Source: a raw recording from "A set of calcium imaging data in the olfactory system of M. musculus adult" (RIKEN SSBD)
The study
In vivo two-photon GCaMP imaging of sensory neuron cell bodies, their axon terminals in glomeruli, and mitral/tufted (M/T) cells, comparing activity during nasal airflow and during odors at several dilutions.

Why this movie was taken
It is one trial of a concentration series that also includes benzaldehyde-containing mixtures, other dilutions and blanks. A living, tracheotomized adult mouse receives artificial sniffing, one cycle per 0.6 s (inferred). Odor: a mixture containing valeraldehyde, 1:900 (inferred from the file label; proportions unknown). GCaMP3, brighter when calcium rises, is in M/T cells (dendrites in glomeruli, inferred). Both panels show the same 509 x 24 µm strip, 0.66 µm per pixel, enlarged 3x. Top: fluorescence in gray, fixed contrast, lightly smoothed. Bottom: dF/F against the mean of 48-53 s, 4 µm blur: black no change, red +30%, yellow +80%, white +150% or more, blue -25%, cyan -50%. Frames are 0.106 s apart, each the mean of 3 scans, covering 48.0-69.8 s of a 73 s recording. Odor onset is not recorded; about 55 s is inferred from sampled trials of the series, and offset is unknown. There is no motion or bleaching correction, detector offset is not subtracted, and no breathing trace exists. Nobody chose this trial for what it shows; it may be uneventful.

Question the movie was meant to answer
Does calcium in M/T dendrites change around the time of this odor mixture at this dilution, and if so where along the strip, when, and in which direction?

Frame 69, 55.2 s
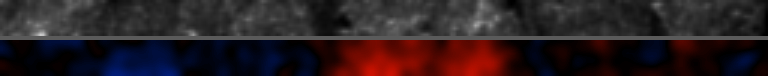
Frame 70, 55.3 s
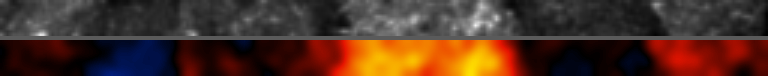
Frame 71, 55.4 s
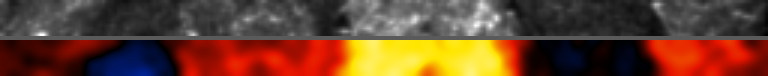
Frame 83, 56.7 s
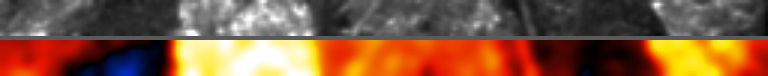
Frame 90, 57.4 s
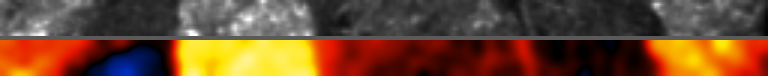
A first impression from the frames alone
One domain loses both its calcium level and its sniff rhythm while its neighbors are excited. Seen: GCaMP3 drops at 55.2 s, when its resting rhythm should rise, and stays near -10 to -15% in its darkest part. It is almost flat across several sniffs and sharply bordered at about 115 µm by dendrites exceeding +100%. The rhythm begins to return near 60 s and reaches about +20% from 61.9 s. The drop begins with the middle group's first rise, before the adjacent 115-210 µm group is visibly active, so that neighbor's output is unlikely to have started it. Inference: the odor may withdraw airflow-driven sensory input (receptor antagonism or presynaptic inhibition), or periglomerular inhibition may clamp the dendrites. Loss of modulation, not only of mean, points to a blocked sniff drive. Scattered light from the bright neighbor would make the true decrease larger.

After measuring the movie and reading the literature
Odor silences one glomerulus's sniff rhythm beside excited neighbors
When the odor mixture arrives, one small patch of smell-relay dendrites nearly stops pulsing with each artificial sniff and stays close to its between-sniff low while nearby patches light up; this happened in all four odor trials examined, in one mouse, and not in the one no-odor trial.

The tests that would settle cause (sensory-terminal imaging, single odors, GABA block, a calcium-independent marker) cannot be run on these movies. What follows is one domain, one mouse, one strip.

Mitral/tufted (M/T) dendrites at about 72-110 µm normally pulse with each artificial sniff, about 15% either side of their mean. In this trial the pulse due at 55.2-55.4 s does not come. Amplitude falls to 1.7% and the mean sits at -15%. No odor-free window in five movies is as flat (smallest 9.8% peak-to-peak, against 2.1% here). The same loss occurs in 4 of 4 odor trials and 0 of 1 blank.

One description needs changing. The -15% level is this domain's own ordinary trough, so the average mostly shows missing rises. The core does go below trough in 3 of 4 trials, but not in benzaldehyde 1:300. Texture contrast falls below trough level in 4 of 4, suggesting deeper suppression masked by stray light (inference).

The airflow did not stop: 18 of 20 other domain-trials keep their rhythm. Domain A loses it too at benzaldehyde 1:2700 and partly at valeraldehyde 1:100. B does not shift in-plane and resumes near its old phase. Averaging three scans cannot flatten a 0.6 s cycle, and the blank passed through the same processing. The slow rise after odor in this movie is matched by the blank and is not an odor rebound.

The adjacent bright domain did not start the silence: it departs later in 4 of 4 trials, by one or two frames. Nor does it hold it: at 1:100 the silent domain resumes while that neighbor averages +153%. But a domain farther along is active in the same frame or one frame earlier in all four, so fast lateral or within-glomerulus inhibition remains possible. Loss of rhythm does not identify blocked input, since clamped dendrites would look the same. I lean to glomerular-layer inhibition (55%) over receptor-level inhibition (35%); both are untested.

The nearest paper opened, PMC11908152, already describes suppressed M/T glomeruli, some switching to excitation at higher concentration. PMC6597857 reports suppression under artificial inhalation. What remains is a cycle-resolved case of a known kind. The likely source, Iwata and colleagues 2017, could not be read and may plot it. A shorter silence at stronger dilutions appears at a half-amplitude threshold (21-24 against 38-42 windows) but fails at stricter ones, so it is only a weak lead.

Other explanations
(1) Receptor-level inhibition or antagonism removing airflow drive, about 35%. For: loss in the first odor sniff in 4 of 4; OSN antagonism is widespread (PMC7335155). Against, weakly: at 1:100 suppression ends while neighbors are strongly excited, needing adaptation or mixed kinetics. Not excluded.
(2) Inhibition from adjacent neighbor C alone, about 5%. Against: B departs before C in 4 of 4; at 1:100 B averages +28% with amplitude 20.6% while C is +153%. D is not excluded as a source, since B never leads D.
(3) Focus shift or motion, below 3%: at most 0.1 px in-plane, and other domains keep rhythm; axial shift is not measured directly.
(4) Detector undershoot beside a bright region, below 2%: B recovers while C is bright.
(5) Whole-field airflow change or drift, below 2%: 18 of 20 domain-trials keep rhythm; blank negative.
(6) Two antiphase inputs cancelling, about 3%: should not bring the mean to trough.
Loss of modulation does not by itself show a blocked sniff drive; clamped dendrites give the same trace.

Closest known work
Nearest: PMC11908152 (passages read): two-photon M/T glomerular calcium in awake mice; 125 glomeruli decreased with concentration and 92 went from suppressed to excited; model ties the latter to PG inhibition. Same: suppressed M/T glomeruli, some turning to excitation with strength. Differs: awake, natural breathing; no sniff-cycle-resolved loss of the airflow rhythm in the passages read. Left as new: that cycle-by-cycle flattening in one repeated case.
PMC6597857 (passages read): M/T imaging with artificial inhalation; suppression rare with GCaMP6f (8 of 93 MC-odor, 5 of 240 sTC-odor), said to be more prevalent at 2 Hz inhalation in work it cites. Differs: inhalation-triggered dips in cells.
PMC7378796 (passages read): sniff-locking of OSN and M/T signals, inhibitory odor responses in both M/T types.
PMC7335155 (passages read): OSN-level mixture antagonism; not M/T.
PMC13116878 (passages read): airflow drives part of basal glomerular activity.
PMC6367436 (abstract only): sparse lateral inhibition.
Iwata 2017: not opened.

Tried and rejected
Neighbor C as sole cause: rejected on timing (4 of 4) and early recovery at 1:100. In-plane motion, detector undershoot, repeated frames, saturation, rhythm doubling: checked, rejected. Odor-specific rebound in this movie: rejected, the blank drifts up equally. Shorter silence with stronger odor: kept only as a weak lead, since it fails at strict thresholds. Universal drop below trough: rejected, 3 of 4 in the core and 1 of 4 clearly in the whole region. Uniqueness: rejected; D falls to -19% (SD 1.3%) at 1:100 and -17% at 1:300 at 59-61.5 s, and A to -37 and -31% at 63-66 s. Two scripts stopped on errors and were rerun. No search returned the source paper.
Could processing have made it? Averaging 3 scans (0.106 s) per frame trims a 0.6 s cycle by only about 5% (calculated), and applies equally before odor and in the blank. Smoothing and scattered light mix domains, which would add a neighbor's signal, not flatten B. The excerpt has no pre-48 s data. Detector offset is not subtracted, so percentages are understated.

